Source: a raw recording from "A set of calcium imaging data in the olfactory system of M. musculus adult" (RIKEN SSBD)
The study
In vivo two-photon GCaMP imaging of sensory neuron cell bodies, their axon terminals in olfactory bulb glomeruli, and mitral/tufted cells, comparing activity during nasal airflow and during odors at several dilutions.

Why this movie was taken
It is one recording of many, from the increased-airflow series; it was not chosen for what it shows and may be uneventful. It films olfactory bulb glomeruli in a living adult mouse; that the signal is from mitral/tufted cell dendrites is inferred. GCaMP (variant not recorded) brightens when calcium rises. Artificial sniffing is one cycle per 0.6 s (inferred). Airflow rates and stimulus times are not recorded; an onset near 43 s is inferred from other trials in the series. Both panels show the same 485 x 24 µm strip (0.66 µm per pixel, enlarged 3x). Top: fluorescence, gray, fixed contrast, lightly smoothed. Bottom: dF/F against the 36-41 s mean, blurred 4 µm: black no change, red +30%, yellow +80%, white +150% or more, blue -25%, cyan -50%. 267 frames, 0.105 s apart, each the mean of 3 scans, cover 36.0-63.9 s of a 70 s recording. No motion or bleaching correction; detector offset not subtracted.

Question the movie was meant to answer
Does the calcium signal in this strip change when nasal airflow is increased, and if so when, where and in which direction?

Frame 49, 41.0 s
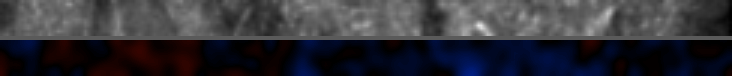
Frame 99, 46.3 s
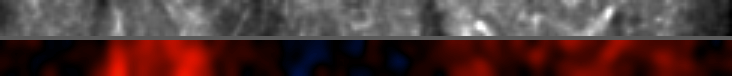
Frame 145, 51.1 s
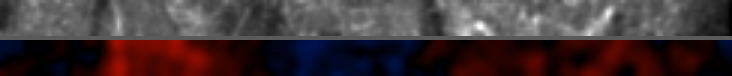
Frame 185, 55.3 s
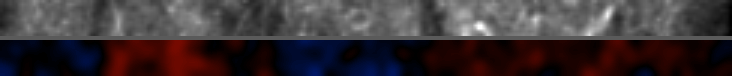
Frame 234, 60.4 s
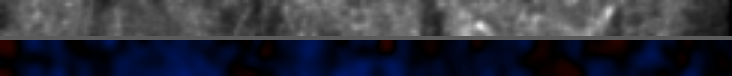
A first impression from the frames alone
The sustained calcium load fades strongly while the swing with each sniff is better preserved. Seen: sniff peaks fall from about 45% to 16-18%, and the level left between sniffs from about 23% to about 5%. The swing falls only from about 20% to 11-12%, and then stays nearly constant until about 55 s. The resting swing is already about 6-8% from trough to peak, so the late response is largely an enlarged resting rhythm on a small offset. Inference: a tonic component may adapt within about 5 s, leaving a phasic, sniff-locked one. Sensory adaptation, presynaptic inhibition of axon terminals, loss of persistent dendritic depolarisation, or nonlinear GCaMP summation could each produce this. The slow downward drift of a few percent is too small to explain most of the fall.

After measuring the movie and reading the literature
Steady and sniff-locked calcium fade together
When airflow appears to rise, one spot in the mouse smell centre brightens and then fades within seconds, and once its resting sniff rhythm is allowed for, the steady brightness and the extra sniff-by-sniff swing shrink by about the same fraction.

What cannot be tested comes first: there is one trial, no flow record, no repeat movie, no known indicator kinetics, and no terminal imaging. Everything below is about one presumed glomerulus in one movie.

A patch of mouse olfactory bulb brightens sharply near 43.3 s, when airflow is inferred to rise, then dims over a few seconds to a plateau that ends near 55.5 s, pulsing with each 0.60 s artificial sniff. The first reader saw the brightness between sniffs fade strongly while the pulse held up better, and inferred a tonic part that adapts and a phasic part that remains.

The raw numbers are real: the mean falls from 0.30 to 0.11, the fitted swing from 0.176 to 0.115. But the comparison is uneven. The mean is measured against rest, so rest is removed. The swing is not: at rest the patch already swings by 0.074 at the same frequency. With that rhythm subtracted, extra swing falls to 0.52-0.59 of its early value and extra mean to 0.46-0.52. The difference between the two includes zero in 72 of 72 variants of window, start and baseline, all from the same trial. A shared envelope fits better than a constant extra swing, and separate envelopes are not worth their parameters. A fully preserved swing would have been detected in 60 of 60 synthetic runs.

Several results go the other way. With the onset included, the difference leans positive in 35 of 36 variants. A half-strength dissociation would have been caught in only 27 of 60 runs. An autocorrelation-adjusted BIC, which I do not trust because its sample size differs between models, would favour constant swing. And the field further right leans towards dissociation: 14 of 36 intervals lie above zero with onset, 0 of 36 without, and in its part 440-495, 26 and 12. Its extra swing is only about 0.03, and part 560-610 shows almost no difference.

So a fully preserved sniff-locked component is unlikely in the glomerulus named, a modest preference is possible, and the right field is open. The simplest reading of the named glomerulus is one sniff response, scaled down as a whole. Whether sensory adaptation, presynaptic inhibition or a settling flow does the scaling is untested. Simulated scaled inputs through a 0.2-0.8 s indicator also fade together.

The nearest paper opened, PMC8059884, already shows tonic and inhalation-coupled signals with adaptation over repeated odor inhalations; PMC3027679 shows that airflow alone patterns bulb output. What the finding adds is mostly a reference-level effect, hence the low score.

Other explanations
1) Tonic part adapts, phasic part stays (first reader). A fully constant swing is rejected: synthetic detection 60 of 60, data 0 of 72, worse BIC. A modest version survives: probability about 0.2 in this glomerulus.
2) The same dissociation in the right-hand field, columns 440-610. For: a check ratios 0.54 (mean) against 0.84 (swing), interval 0.04..0.64 without drift correction; a check difference positive in 36 of 36 variants with onset (14 intervals above zero) and 35 of 36 without (0 above zero). Part 440-495: 26 of 36 with onset, 12 of 36 without. 620-670: 3 and 6. Against: 560-610 shows almost none (median +0.01 and -0.02; 3 and 0); 500-555 2 and 0; intervals with drift baselines reach zero; tied and constant fit nearly equally (BIC -2171.8 vs -2168.7). Extra swing there is only about 0.03, so the ratio is unstable. Cannot tell.
3) Linear indicator kinetics. With 0.2-0.8 s decay, simulated scaled identical inputs give nearly equal tonic and phasic ratios (e.g. 0.58 and 0.60). With 1.5 s decay the tonic part lasts longer, the opposite of the claim. Real kinetics unknown.
4) Indicator nonlinearity compressing early swings. First-window swing/mean is lowest (0.36); no trend after. Not excluded for onset.
5) A flow that overshoots and settles. No record. The right field decays more slowly (tau about 6.5 s against about 2 s from onset), so flow alone would need glomerulus-specific sensitivity. Not excluded.
6) Drift, motion, bleaching: too small.

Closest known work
Nearest opened: PMC8059884 (passages read): glutamate imaging on mitral/tufted dendrites with repeated 2 Hz inhalations; adapting and facilitating responses, tonic and inhalation-coupled components, adaptation commoner overall and stronger at high concentration. Same: sniff-locked signal with a tonic part and adaptation over seconds. Differs: odor, not airflow; glutamate, not calcium. Left as new: only a quantitative comparison of tonic and phasic fading under airflow, in one glomerulus, with a negative result.
PMC3027679 (passages read): deodorized nasal flow in anesthetized rat patterns mitral/tufted firing; slow LFP not changed by flow rate without odor. Differs: electrophysiology; no tonic/phasic decay in the passages read.
PMC6597857 (passages read): artificial inhalation with GCaMP6f; clean-air responses in 9.5% of superficial tufted cells, 0 of 89 mitral cells. Differs: 0.25 Hz.
PMC7378796 (passages read): sniff-locked GCaMP6f in terminals and mitral/tufted cells; cites a GCaMP6f decay of about 150 ms. No flow step.
PMC13116878 (passages read): cites airflow-evoked responses in about half of glomeruli.
PMC8474650 (passages read): bulb output adapts to repeated odor while input is stable. PMC4585128 (abstract opening only): prolonged odor habituation attributed to reduced peripheral input.
PMC3610170 (passages read): activity changes with sniff bursts without odor.

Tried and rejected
A check: first decode with the wrong blue scale gave a resting swing of about 0.11, as large as the late swing; corrected in a check. Peak-minus-trough was replaced by phase-locked fits because extremes are inflated by noise. BIC with an effective sample size was not used, since each model had a different effective n; taken at face value it would favour constant swing on the left (-283.4 vs -263.2 from 43.4 s; -263.3 vs -243.6 from 44.5 s), against my reading. A check varied window length, start and baseline, with and without onset.
Processing: each frame averages 3 scans, which lowers the swing by about 5% (factor 0.951) but equally early and late. An unsubtracted detector offset scales mean and swing alike; the gray panel, with a different floor, gives the same ratios (difference -0.01..0.11, 0 of 36 intervals above zero). The 4 um blur and the 24 um strip can mix in neighbours or neuropil; this was not removed. Referencing to 36-41 s removes the resting level and leaves the resting swing: this is the step that produces most of the apparent effect.

